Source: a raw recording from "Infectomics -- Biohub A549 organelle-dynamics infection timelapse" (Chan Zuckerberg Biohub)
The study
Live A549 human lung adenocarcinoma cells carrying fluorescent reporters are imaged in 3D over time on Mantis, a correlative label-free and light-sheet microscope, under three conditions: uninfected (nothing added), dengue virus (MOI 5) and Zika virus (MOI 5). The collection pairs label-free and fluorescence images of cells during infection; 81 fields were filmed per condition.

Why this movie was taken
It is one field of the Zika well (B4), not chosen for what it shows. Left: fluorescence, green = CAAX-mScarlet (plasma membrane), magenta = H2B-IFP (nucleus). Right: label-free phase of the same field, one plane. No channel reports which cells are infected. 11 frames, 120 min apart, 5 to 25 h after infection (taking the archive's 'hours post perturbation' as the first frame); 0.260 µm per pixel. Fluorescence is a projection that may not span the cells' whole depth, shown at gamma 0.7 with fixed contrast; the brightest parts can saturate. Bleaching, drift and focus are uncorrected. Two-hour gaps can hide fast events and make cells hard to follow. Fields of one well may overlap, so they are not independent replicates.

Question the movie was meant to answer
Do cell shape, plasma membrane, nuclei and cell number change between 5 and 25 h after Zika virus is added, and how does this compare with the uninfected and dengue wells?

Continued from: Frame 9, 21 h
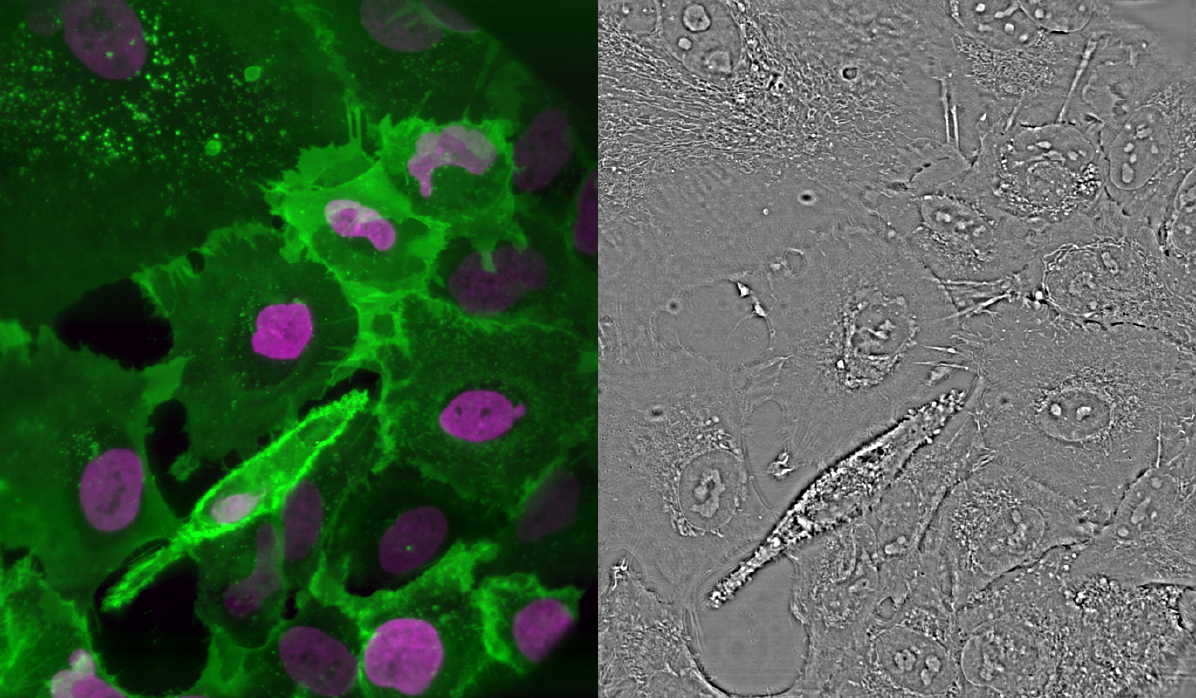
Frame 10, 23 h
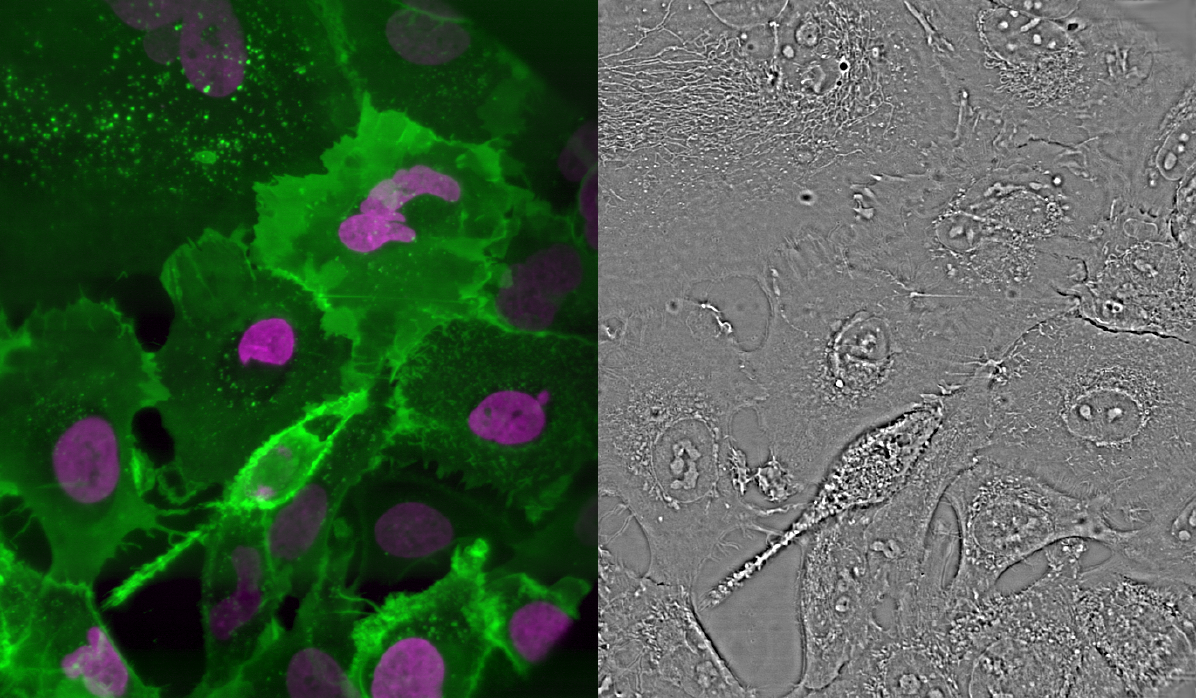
The spindle cell is contracting its body. Since 21 h it has become shorter and broader, while its rear has drawn out into a thin, branched tail that still holds on. Its nucleus no longer reads as one oval: two H2B patches lie at opposite ends of a faint rim around a weakly labelled interior, and the total H2B signal is only about a third of that at 21 h. Chromatin collapsing to the edge of a failing nucleus would explain this, as would part of the nucleus leaving the imaged depth; so little H2B in such small patches fits a division poorly. It is the first real candidate for damage, but the projection cannot settle it, and Zika cannot be assigned.

The daughters have spread into one broad, serrated sheet, their misshapen nuclei touching or overlapping, with no clear border between them. Strong overlap or failed cytokinesis with re-fusion would both explain this.

The central nucleus keeps a small outline, now with a fold and a pointed notch. Its H2B is no brighter than before, so it has not condensed, which speaks against early mitotic entry and favours deformation. Around it, cells have re-formed contacts and narrowed the gaps, so adhesion continues. The nuclear bud persists.

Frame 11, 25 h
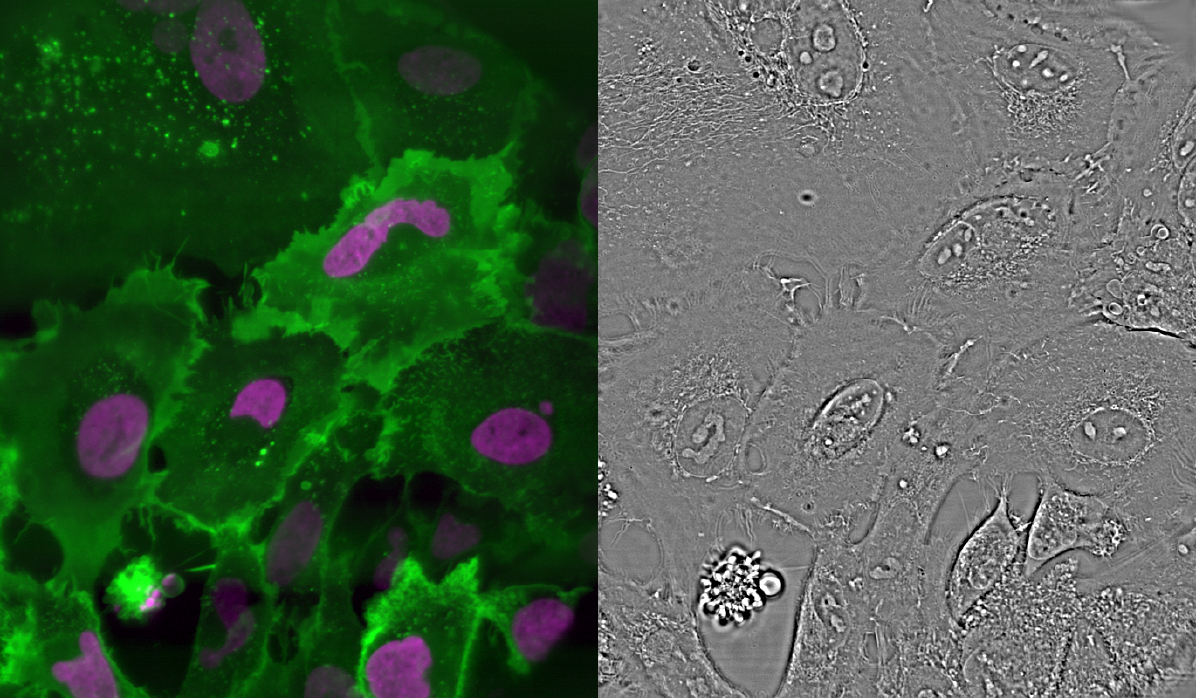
The spindle cell has almost certainly died. It has let go of its front and collapsed into a small, blebbed body near its old tail anchor, with compact H2B fragments and an adjoining membrane blister. Its highly refractile, clustered surface in phase fits apoptosis better than mitotic rounding. This supports early damage as the reading of its odd nucleus at 23 h. Zika can trigger apoptosis, but one death of unknown infection status cannot be assigned to it.

The central cell has spread into the vacated space. Its H2B outline is now deeply notched and down to about 147 µm², yet the phase outline extends over the hollow, where granular material lies. Organelles or a viral membrane mass could be pressing there, or a tilted nucleus could be partly outside the imaged depth. Uninfected cells in this experiment show the same notch beside a granular heap, so it is no sign of infection by itself.

Below the ruffled cell, one dim cell has probably divided: two compact cells with nuclei of about 104 and 87 µm² replace its single oval nucleus of 243 µm². The nuclear bud is now a separate H2B body about 3.5 µm across, on the opposite side of the nucleus from where it began, which favours a micronucleus. The daughters' nuclei still touch or overlap in one sheet. Division and spreading thus continue alongside one death.

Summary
A549 cells crawl by pushing out actin-driven sheets and contracting their rears, while adhesions to the substrate and to neighbours hold, stretch or release. At 5 h they were mostly separate. By 11–13 h they had spread and closed many central gaps, but contacts reopened at 15 h and 21 h and partly re-formed by 23–25 h, so the sheet was continually renegotiated. One upper cell almost certainly divided between 15 and 17 h: two small, H2B-dense nuclei appeared, then enlarged. A second division below the ruffled cell by 25 h is only probable.

Nuclei were mostly interphase, but notches came and went: one was present at 5 h and gone by 7 h, and two at 9 h were gone by 11 h, one of these returning at 19 h. From 19 h several nuclei were strongly bent, lobed or indented. The strongly CAAX-labelled spindle cell stretched by 15 h, contracted with an abnormal nucleus at 23 h, and was a blebbed body with compact H2B fragments by 25 h, almost certainly apoptotic. Most cells stayed spread and adherent.

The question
This movie answers it partly. Cell shape and membrane changed constantly, by spreading, ruffling and retraction. Cell-free area fell from about 31% to 14% of the field, and clearly indented or lobed H2B outlines rose from 4 of 33 (5–11 h) to 16 of 49 (19–25 h), counting the same nuclei repeatedly and touching nuclei as one.

Three uninfected fields show the same behaviour: ruffles, retraction fibres, divisions, and notched or lobed nuclei in 34 of 151 outlines early and 56 of 199 late. One dengue field gave 6 of 31 and 9 of 38. Late nuclear deformation is therefore not specific to Zika here. The single death, and a similar one at 25 h in a second Zika field, have no equally clear match in those uninfected or dengue fields, but unlabelled refractile bodies occur there too, and two deaths are too few to compare. Other work found that A549 cells with intact RIG-I kept their confluency for six days after low-dose Zika (PMC7349056), so sparse death by 25 h is unsurprising. Infection is unmarked and each condition is a single well, so no change can be assigned to Zika.

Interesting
1. The central nucleus creased at 21 h and was deeply notched at 25 h, with granular material in phase at the hollow. Its H2B outline shrank from about 262 to 147 µm² without brightening, so it did not condense; it rounded up, tilted or was dented. Zika replication vesicles cluster on one side of the nucleus in most infected A549 cells by 24 h (PMC13288479) and could lie there, but an uninfected nucleus took on and lost the same shape. Staining for dsRNA or NS3, ER and lamin after imaging, in all three conditions, would separate these.

2. The presumed sisters seem to share one sheet by 23–25 h, their H2B forming a continuous arc. This could be failed abscission with re-fusion, giving a binucleate cell, or mere overlap. In an uninfected field two abutting nuclei later moved apart in separate cells, so my confidence in fusion is low. Full 3D stacks, faster imaging and midbody labelling would tell.

3. The ruffled cell's nucleus carried a bud from 5 h to 23 h. It travelled roughly halfway round the nuclear rim while the nucleoli held their places, and lay clear of the nucleus at 25 h. That favours a micronucleus already present at 5 h and sliding over the nuclear surface, over a bleb pinching off late; moderate confidence, since no thin link can be excluded. 3D imaging, lamin and cGAS labelling would test its envelope and continuity.

